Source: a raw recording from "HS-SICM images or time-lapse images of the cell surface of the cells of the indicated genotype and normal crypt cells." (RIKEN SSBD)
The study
The authors use high-speed scanning ion conductance microscopy (HS-SICM), in which a glass nanopipette maps surface height point by point without contact or labels, on live cells from mouse normal intestinal crypt organoids, mouse intestinal tumour organoids with different driver mutations, and human colon cancer organoids.

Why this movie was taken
It is the AKF recording (ApcΔ716 KrasG12D Fbxw7-/-) in a collection that lets cell surfaces be compared across genotypes and with normal crypt cells; there is one recording per condition. No stimulus is recorded. Single top-down view of the cell surface (apical, inferred); colour is relative height, dark brown low through gold to white high (usual convention, no colour bar). 23 frames, 22.0 s apart (listed interval, no printed clock), 0 to 484 s. Lateral and height scales are unknown; the field is probably a patch some micrometres wide, interpolated from about 50 x 50 scan points. Each frame appears to have been levelled, so overall rise or fall is not shown. Frames are not aligned, so a shift of the whole pattern may be cell movement or drift. Straight vertical streaks or steps and single-point specks are probably scan artefacts. No label names any structure.

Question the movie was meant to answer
What is the surface relief of AKF cells, and does it change over about 8 min, and if so how?

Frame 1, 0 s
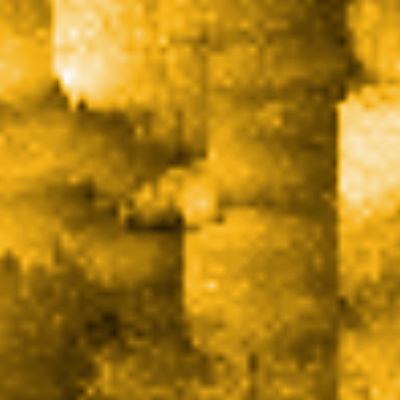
These are living intestinal tumour cells that have lost Apc and Fbxw7 and carry active KrasG12D. In other work, Apc loss keeps Wnt/β-catenin signalling on, KrasG12D drives MAPK and PI3K signalling, and Fbxw7 loss stabilises proteins such as Myc and Notch. The exposed surface, presumably apical, is plasma membrane over an actomyosin cortex. In normal enterocytes, actin bundles hold up a dense carpet of microvilli; in transformed cells, Ras and Rac signalling can favour ruffles and broader protrusions instead. The pipette reads only height, so the recording asks what relief these cells build and whether they remodel it over eight minutes, with no stimulus given.

At the start the surface is strongly uneven. Two tall, broad elevations flank lower, blunt lobes, with troughs and a dark recess between them beside a small central knob. The tallest lobe drops abruptly along a ragged margin but slopes gently on its other side, which would suit an overlapping membrane fold or a cell edge. No regular carpet of microvilli is resolved, though sampling this coarse could miss one. Without a lateral scale, the lobes could be folds on one cell or neighbouring cells, and the straightest vertical steps may come partly from scanning. Movement cannot yet be judged.

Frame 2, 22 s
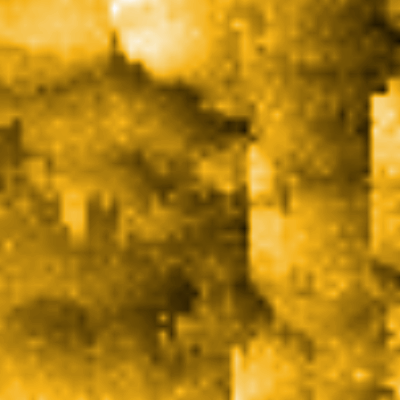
The AKF cells keep their overall relief over these 22 s, but the surface has moved and one deep recess has largely filled. The tallest lobe, the central step, the ragged margin and the small pit beside the step's upper end all shift together by roughly a sixth of the field. That could be the cell sheet sliding or stage drift, so it is not proof of migration.

Allowing for that shift, the dark slit under the small knob has risen to nearly middle height, while the knob stays against the step as a low shelf. The central lobe's margin stands as a higher crest, and the ragged margin beyond the shelf now reads as an elongated, notched ridge. Cortical actin assembly or actomyosin contraction could push up and fold the membrane in seconds, as in ruffles, closing a gap beneath a fold.

The second tall elevation moves only a little over half as far, so the lower surface between it and the central step narrows. However, drift during a scan can also squeeze distances, and levelling can alter relative height. The tall patch newly seen beyond the central lobe has probably mostly entered the field rather than grown.

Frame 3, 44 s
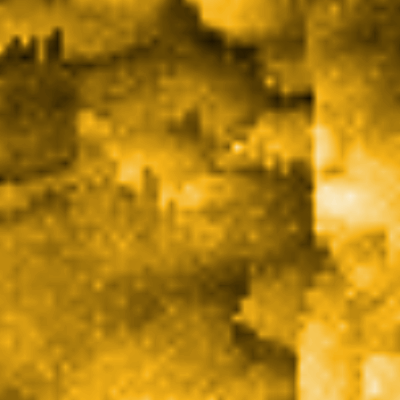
The AKF surface keeps its plan while its folds are locally reshaped. The central step, the pit beside it, the tall lobe's tip and the notched ridge again travel together by about a sixth of the field. Such steady transport still fits drift or whole-sheet sliding, and it probably carried both tall elevations partly or wholly out of view and brought in the broad hollow beyond the ridge.

Allowing for that shift, the notched ridge has become a more continuous raised band, the trough between it and the shelf abutting the step has partly filled, and the shelf reaches further into the low ground. A lower lobe has also become a sharper, pointed projection with a deeper trough beneath it. These uneven changes are hard to explain by uniform drift and suggest membrane folding, probably driven by cortical actin assembly and myosin tension. The central crest looks broader and taller, but levelling after the tallest areas left could exaggerate this.

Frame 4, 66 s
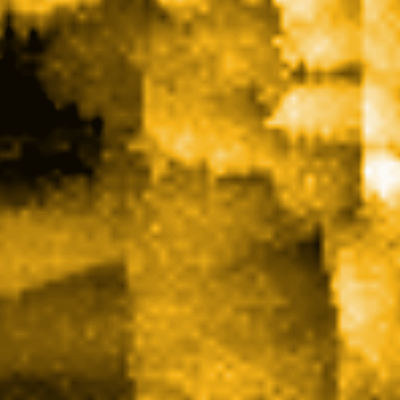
The AKF cells keep reshaping in patches, with low ground filling in one place while a protrusion is lost in another. Allowing for a continued shift of about an eighth of the field, the shelf beside the central step has spread into a broad tongue whose pointed tip reaches further over the low ground. The surface across the narrow trough has risen too, leaving the trough as a thin cleft, while the ground beneath the shelf is shallower. This would suit a ruffle-like fold advancing by cortical actin assembly, though swelling or a moving neighbouring cell edge could look similar.

Meanwhile the lower pointed projection has largely gone, leaving a blunter margin, so its sharpening was brief; retraction is one explanation. The very deep hollow beyond the ridge probably mostly entered with the shift. It could exaggerate heights elsewhere through levelling, but not the tongue's longer outline. The new drop along a straight edge below the hollow may be a scan step.

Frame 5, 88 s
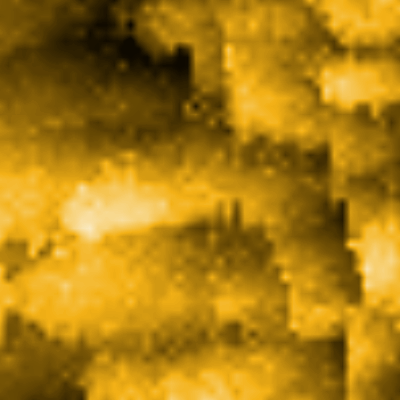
The AKF surface is now reshaping mainly around the deep hollow, whose floor has become shallower next to a rising ridge. Allowing for the shift, much of what was the deepest ground now slopes gradually up to this ridge, which has become the tallest relief. Cortical actin pushing up a fold, or local swelling, could do this, but part of the ridge has just entered the field and levelling may exaggerate its height.

The ridge's sharp lower edge travelled with the surface, so that edge is probably real relief. The low basin beneath it, however, has become a broad raised lobe, and the straight side wall that bounded it has no counterpart. A swelling or fold could fill the basin this fast, but the loss of a straight wall suggests that a scan offset had made it look deeper.

Beside the central lobe, the tongue has lost its pointed tip and is blunter, so that advance, like the earlier projection, was brief.

The hollow and ridge moved several times farther than the tall lobe across the field, narrowing the central lobe between them. Contraction could gather the surface this way, but drift that slowed during the scan would look the same.

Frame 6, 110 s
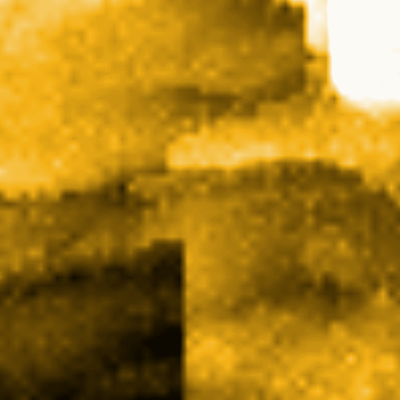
The AKF surface keeps its layout through a faster displacement, about three tenths of the field, while the ridge beside the hollow is reshaped. Its sharp edge and the trough below it travel together again, supporting real relief. The ridge's crest is narrower, a new cleft runs along its upper flank, and much of the hollow's floor appears shallower. Cortical actin and myosin could tighten a broad fold into a thinner one, though levelling may alter the apparent depth.

The deep, straight-edged basin has mostly just entered the field, and its corner matches low ground already beside a steep edge at 88 s. Its upper part is different: it lies where the surface was raised at 88 s, and the straight wall now runs on past the old edge. Sudden local collapse is conceivable, but a height offset during the scan would more simply give such a straight wall.

The central lobe probably lies where the surface now reads extremely high. Rapid bulging, such as a bleb, is conceivable, but so smooth and abruptly bounded a plateau could be saturated height or a pipette tracking fault, so growth is unproven. The faster shift still cannot separate cell movement from drift.

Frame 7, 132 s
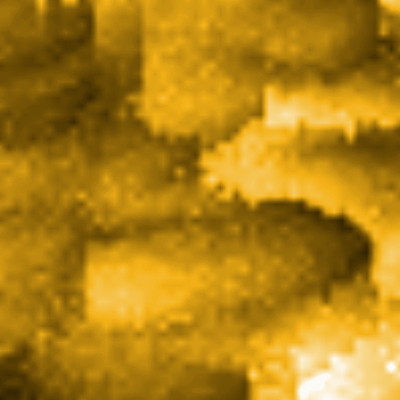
The AKF cells keep the same broad folds, but the surface beneath the ridge has been reorganised most. The ridge, its trough and the low seam along the basin's upper margin move together by about a quarter of the field, so these landmarks still allow tracking.

Allowing for that shift, the small shelf under the ridge has become a taller, pointed fold with a crest curving around a deep pocket. Cortical actin assembly pushing the membrane up, with myosin tension bending it, could do this, though levelling may exaggerate the height.

The basin's floor now reads as a raised mound merging into neighbouring ground, and its straight wall is no longer recognisable. Rapid swelling or folding is possible, but the wall's disappearance within one scan supports a scan offset that made the basin look deeper at 110 s. The tall mass at the lower margin has mostly just entered, and the suspect plateau has left the field untested.

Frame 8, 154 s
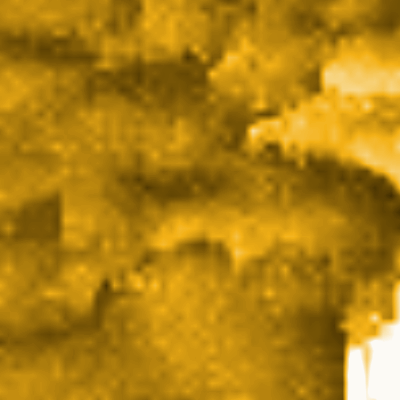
The AKF surface is thinning its folds while the relief between them is remodelled. The ridge, curved fold and pocket travel together by about a sixth of the field, slower than in the last interval. Allowing for that, the fold's blunt end has narrowed into a tapered tip with a small cleft along its upper flank, and much of the trough between fold and ridge has filled. Cortical actin assembly with myosin tension could draw out one edge while swelling or folding raises the trough, though the tip's advance is close to one scan step.

The mound on the basin floor persists as a narrower, arched crest, supporting real relief there, but a notch now undercuts it and a broad, smooth dome occupies the lower ground beyond. Part of that dome has just entered the field.

The tall mass has followed the shift, so it is probably a real elevation. Its flat, straight-sided top may be saturated height or poor tracking, so a sudden bleb remains unproven.

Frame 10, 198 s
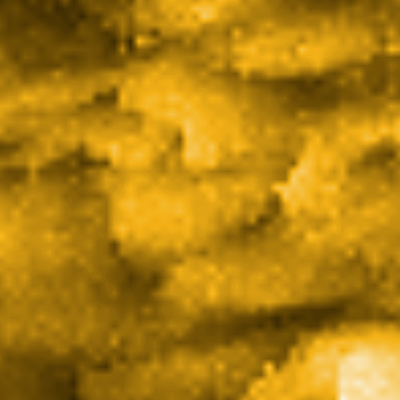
The AKF cells carry their folds along while closing one recess and briefly opening another. The surface moves about an eighth of the field, then nearly a quarter, with lower parts moving farther in the first step. Accelerating drift or uneven sheet sliding could explain this.

The tapered fold is still slender at 176 s, supporting thinning, and has then largely left the field with the ridge. The cleft where the dome meets the neighbouring lobe widens into a deep wedge, then narrows, its lower part shallower, beneath the dome's raised, ragged rim. Above it, the small straight-walled recess survives into 176 s, so it is probably real, but by 198 s only a slit remains beside a hooked projection. Local actin-driven folding or cortical relaxation could fill these gaps, though levelling may exaggerate the lobe's new height.

The arched crest persists, still undercut. A tall elevation stays near the same corner despite the transport, so it is probably newly arriving surface, and I cannot treat it as one growing bleb.

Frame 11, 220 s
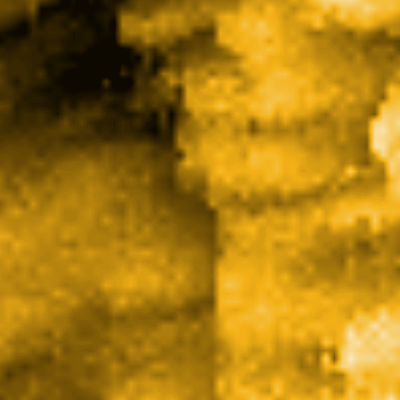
The AKF cells fill in narrow clefts while a deep hollow appears beside the main lobe. The dome's ragged rim, the lobe and the seam above it shift together by about a quarter of the field, much as in the last interval. Allowing for that, the slit beside the hooked projection is gone, the cleft under the dome's rim is shallower, and part of the wedge below the lobe has become a thin seam. Closure of the recess over successive frames favours gradual membrane folding, probably through cortical actin and tension, over one faulty scan.

The hollow has partly just entered, but its inner part lies where the surface previously read much higher. Local retraction is possible. However, the long, straight edge continues below the lobe's real margin where no such wall existed, so a height offset during the scan probably exaggerates the drop.

The tall elevation's ragged margin follows the shift, supporting a real structure, whereas its suspect straight-sided top has left the field.

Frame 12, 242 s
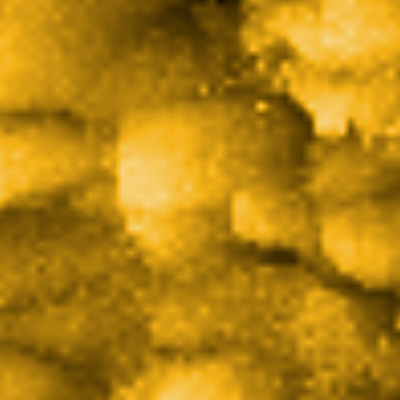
The AKF cells separate lower folds more sharply as the surface moves about three tenths of the field, and the deep hollow beside the main lobe becomes shallower. The main lobe's margin and the faint seam on the lower ground travel together. Allowing for that, more than half of the hollow's floor is still in view and now reads much closer to middle height, so it has filled rather than simply left. Rapid swelling could do this, but so fast a refill also suits a scan offset that exaggerated its depth and weakens the case for local retraction.

The faint seam has become a continuous groove with a deep pit, and the low swelling above it is now a distinct, steep-sided lobe. Cortical tension could draw the groove in while actin or pressure raises the neighbouring membrane; if the groove is a cell border, junctional contraction could do the same. The taller central block is less certain: much of it was intermediate ground before, but its straight side and the levelling may exaggerate the rise.

The long wall below the main lobe has travelled only in part: a middle stretch reappears as the steep side of a rounded lobe, while its lower continuation is gone and was probably a scan offset.

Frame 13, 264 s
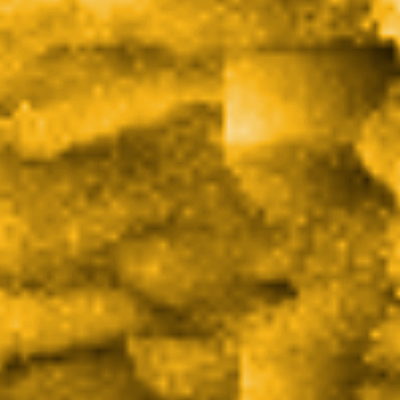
The AKF cells hold their folded plan while the narrow groove beside the central block opens into a broader hollow. The block, the long lobe next to it and the grooves on either side of that lobe travel together by about three tenths of the field, much as in the last interval, so the lower ridges and their deep cleft have probably mostly entered the field.

Allowing for that shift, the groove's pit now lies within a wide depression reaching toward the block, where the ground was intermediate, and the small steep-sided lobe's near margin has drawn back slightly. Cortical tension pulling both flanks apart or inward would suit this, as would local loss of actin support; levelling may exaggerate the depth. A short slit in the lower ground also looks deeper.

The block moved with the surface, so it is probably a real elevation, though its straight side may still be sharpened by scanning. The shared transport still cannot separate sheet sliding from drift.

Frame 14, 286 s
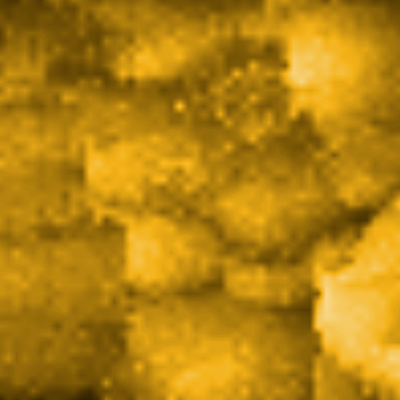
The AKF cells link separate low clefts into a longer groove, so the lobes beside it stand out more clearly. The folds travel together by about a quarter of the field, with lower ones moving slightly farther, which still fits drift during scanning or uneven sheet sliding.

Allowing for that, the short slit that deepened last time now joins the trough under the neighbouring rounded lobe in one continuous line. Cortical myosin could draw membrane inward along such a line, or, if this is a cell border, junctional tension could do so; the height map cannot tell these apart. A notch has also deepened beneath the tall block, whereas the lower cleft looks shallower, so the folds are not all deepening together.

The tall mass below was already largely in view as lower ground with the same steep near side, and that part now reads clearly higher. Actin assembly or local pressure could lift it, though levelling may exaggerate the rise. The straight drop beside the small lower lobe cuts across ground that was formerly continuous and is probably a scan offset.

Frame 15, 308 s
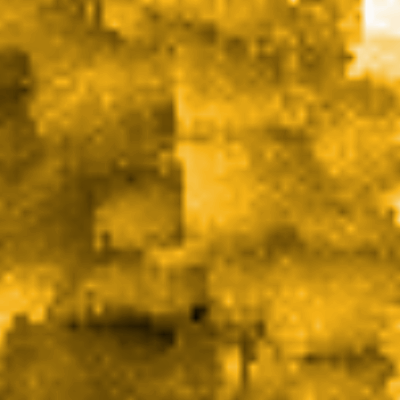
The AKF cells reverse part of their last remodelling: the groove that had just linked up under the rounded lobe has largely filled, so its lobes merge again. The surface moves together by about a quarter of the field, with the rounded lobe and the mound below it still recognisable.

Allowing for that, the notch between the two neighbouring lobes has narrowed to a thin seam, and their steep margins, previously offset, are nearly aligned. In front of these margins, formerly even ground has dropped around one patch that keeps its height, leaving a small isolated lobe joined to the taller relief by a low bridge. Relaxed cortical tension could let the grooves rise while membrane swelling or actin assembly closes the notch; myosin tension or lost actin support could lower the ground around the small lobe. Uneven drift might contribute to the shifted margins.

The deep cleft lay at the field's edge before, so it has mostly entered. The tall block at the opposite edge reads higher than before, but levelling could cause that. The lower lobe's straight drop persists, so part of it is probably real.

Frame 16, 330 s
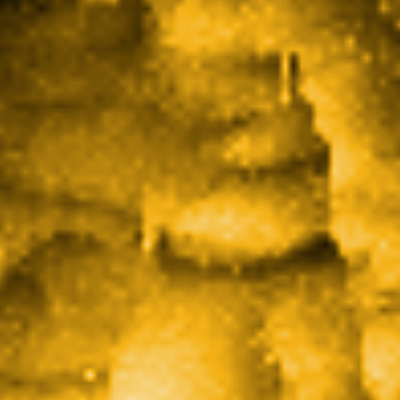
The AKF cells raise one fold while squeezing its neighbour and sharpening the cleft between fold and block. The central block's margin, the small lobe and the deep cleft move together by about a third of the field, so the tall mass at the lower margin has mostly just entered.

Allowing for that shift, the lobe above the deep cleft has changed from intermediate ground into a broad, high, rounded bulge, and the gap to its tall neighbour has filled. The small lobe above is narrower, and the raised bridge that joined it to the block is now a deep notch. Cortical actin assembly or local pressure could lift the bulge while myosin tension draws the notch in; levelling may exaggerate the heights but would not remove the bridge.

The deep cleft now runs continuously into the neighbouring pit, though its floor looks shallower in places. It therefore persists as a real furrow, perhaps a fold or a cell border. Uneven drift could contribute to the altered spacing.

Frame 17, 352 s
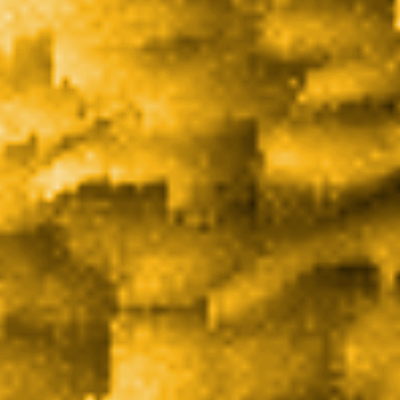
The AKF cells keep the newly raised bulge but cut back its free flank, while ground on either side is reorganised. The bulge, the small lobe above it and the furrows bounding both travel together by about a quarter of the field, so the bulge outlasts one scan and is probably real.

Allowing for that shift, the shoulder on the side away from the former tall block has dropped into a steep trough. Beneath the bulge, the furrow has widened on that side. Below it, the tall mass that had just come into view now reads far lower, leaving a narrow oblique ridge with a deep hollow beside it. Local actin loss or myosin pulling the cortex inward could lower these areas, although straight edges may sharpen the drops and so large a fall in one scan may partly be levelling or an offset.

The broad lobe above the old arched trough now reads much higher, with a ragged, abrupt margin. A fold may be lifting there, but the tall block has largely left the opposite side, so levelling probably exaggerates the rise. The brightest outer folds have partly just entered.

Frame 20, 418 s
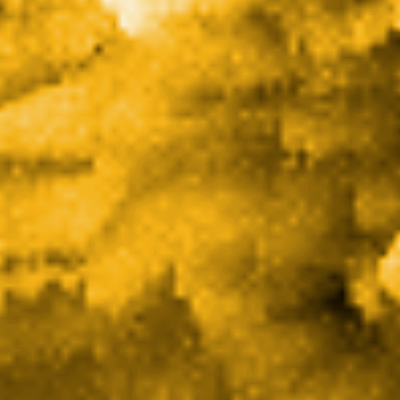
The AKF cells deepen one seam into a cleft while a raised lobe is cut back, and the whole surface moves about three tenths of the field per scan at first, then nearer a quarter by 418 s. The bulge and the hollow below it have therefore left the view, and most of the folds on the trailing side have just entered.

The ragged lobe is still there at 374 s, supporting real relief, and the faint seam above it has become an oblique cleft that persists at 396 s. The thin groove over the tall block shrinks to isolated pits. A stepped lobe behind them narrows at 396 s, then by 418 s is a short, low remnant. Myosin tension could draw the seam in as weakening cortical actin lets the lobe sink.

The block's steep side travels with its small ledge until it reaches the field's edge, so it is more than a scan offset, though scanning may straighten it. The deep hollow now near its foot was shallower low ground at 396 s; levelling may exaggerate that drop.

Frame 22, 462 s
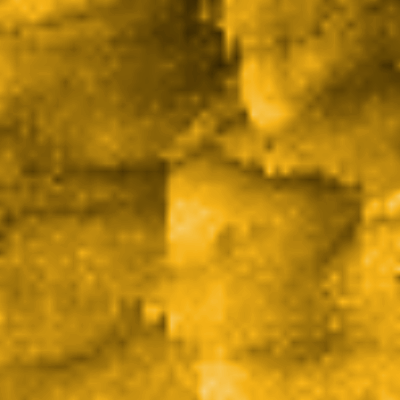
The AKF cells raise low ground into a broad, steep-sided block while the lobe above it narrows. The surface keeps moving by just over a quarter of the field per scan, taking the deep hollow out of view before its drop could be tested.

Allowing for that, the low ground beneath the ragged margin reads higher at 440 s and forms a raised block by 462 s, with a continuous furrow along its upper border. Its far flank has partly filled too. Cortical actin assembly or local pressure could lift this patch; levelling may exaggerate the rise. The block's outer side entered at 440 s and then travels with the surface, so it is probably real, though scanning may straighten it.

The slit across the neighbouring lobes largely closes by 440 s. The lower of these lobes then becomes a narrow finger as ground on both flanks drops, perhaps because myosin draws the cortex inward there. Uneven drift could contribute to the narrowing.

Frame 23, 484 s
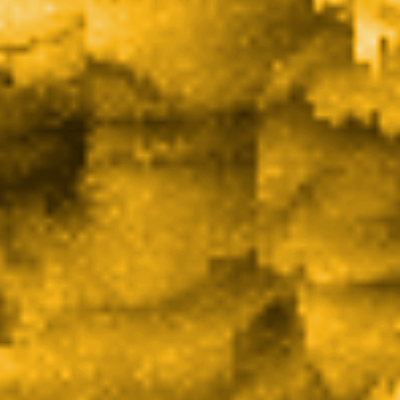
The AKF cells open a pit at the foot of the newly raised block and groove its top, so they are still remodelling as the recording ends. The block's steep side, the finger and the long shallow groove below move together by about a quarter of the field.

Allowing for that, intermediate ground beside the block's lower end has become a deep pocket, although its outer part has just entered. A small knob at the block's foot has also vanished into a wider notch, and the block's pit has lengthened into an oblique groove. Myosin tension or local loss of actin support could lower these patches. The block outlasts another scan, supporting real relief, but reads lower; the just-entered deep hollow cannot explain this by simple levelling, though other tall areas might.

Over eight minutes, these cells show broad folds and clefts remodelled locally within tens of seconds. The persistent transport remains unresolved between sliding and drift, and the molecular cause is untested.

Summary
AKF tumour cells expose plasma membrane over an actomyosin cortex. In other work, their lesions (Apc and Fbxw7 loss, active KrasG12D) support growth signalling, and Ras signalling can favour ruffles over ordered microvilli. At 0 s the surface is broad lobes, steep margins and clefts. The cells then reshape these folds locally within one to three scans: a recess under a knob fills (0-22 s), a tongue advances and blunts (44-88 s), a recess closes (176-220 s), a groove links up and then largely refills (286-308 s), a bulge rises and persists while its flank is cut back (330-352 s), a seam becomes a cleft (352-374 s), and a block rises and is grooved (440-484 s). Cortical actin pushing and myosin tension probably drive this, but neither was seen. The whole pattern also moves, by roughly five field widths in total, so the starting surface is long gone by the end. The movie follows successive patches of surface, each for only a minute or two.

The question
The movie answers partly. AKF cells carry coarse, uneven relief of broad lobes, ledges, furrows and pits, with no regular microvillus carpet resolved (0, 220, 330 and 484 s), although about 50 scan points per side could miss one. On the shared display scale, the spread of height is larger (about 34 units) than in the normal crypt (27), AKT (26) and Apc-only (12) recordings. The relief does change: folds rise, narrow, fuse and split within 22 to 66 s, most convincingly at 176-220, 286-308 and 330-352 s. Once the shift is allowed for, successive AKF scans resemble each other about as much as those of the other three recordings (correlation 0.57 against 0.57-0.63), so there is no sign that the pattern turns over faster than in normal crypt cells. The lobed character persists; the spread of height falls from about 40 to 31 units between the first and last thirds, but over different patches, so this is not a trend in one surface. The movie cannot give heights, sizes or rates in real units, separate sliding from drift, or tell folds from cell borders. The plateau at 110 s may be saturation or poor tracking, and the straight-walled basins at 66 and 110 s and the depth of the hollow at 220 s are probably partly scan offsets. One recording cannot show what is specific to AKF.

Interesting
1. Some folds seem to last under a minute (tongue, 66-88 s; linked groove, 286-308 s). In other cells, linear ruffles form within about a minute and keep cycling, whereas circular dorsal ruffles last 5-30 min [PMC11507850], so the linear kind would fit better; pulsed contraction could too. Confidence: moderate for the changes, low for the cause. Test: faster, drift-corrected scans with an actin reporter, before and after Arp2/3 or myosin II inhibition.

2. Tall lobes are steep on the side where new surface enters and slope gently on the other (0, 330 and 484 s): steep rises on that side are about seven times as common as equally steep falls. The crypt recording shows the opposite asymmetry although its pattern drifts toward the same side, so drift direction alone does not set it. Overlapping, polarised folds or cell edges would suit this, but so would a tilted sample after levelling, or poor pipette tracking on steep rises. Confidence: moderate for the asymmetry, low for the cause. Test: rescan one patch with the scan direction reversed and rotated, alongside a membrane stain.

3. The surface travels about a quarter of the field per scan in a steady direction, against at most about a tenth in the crypt recording and a few hundredths in the AKT and Apc-only ones. If the field were 10 µm, that would be near 7 µm/min, whereas villus epithelium in mice moves at about 5-9 µm per hour [PMC5241155], so drift or bulk movement of the organoid seems likelier than migration. Confidence: low to moderate without a scale. Test: substrate-fixed beads imaged with the cells.

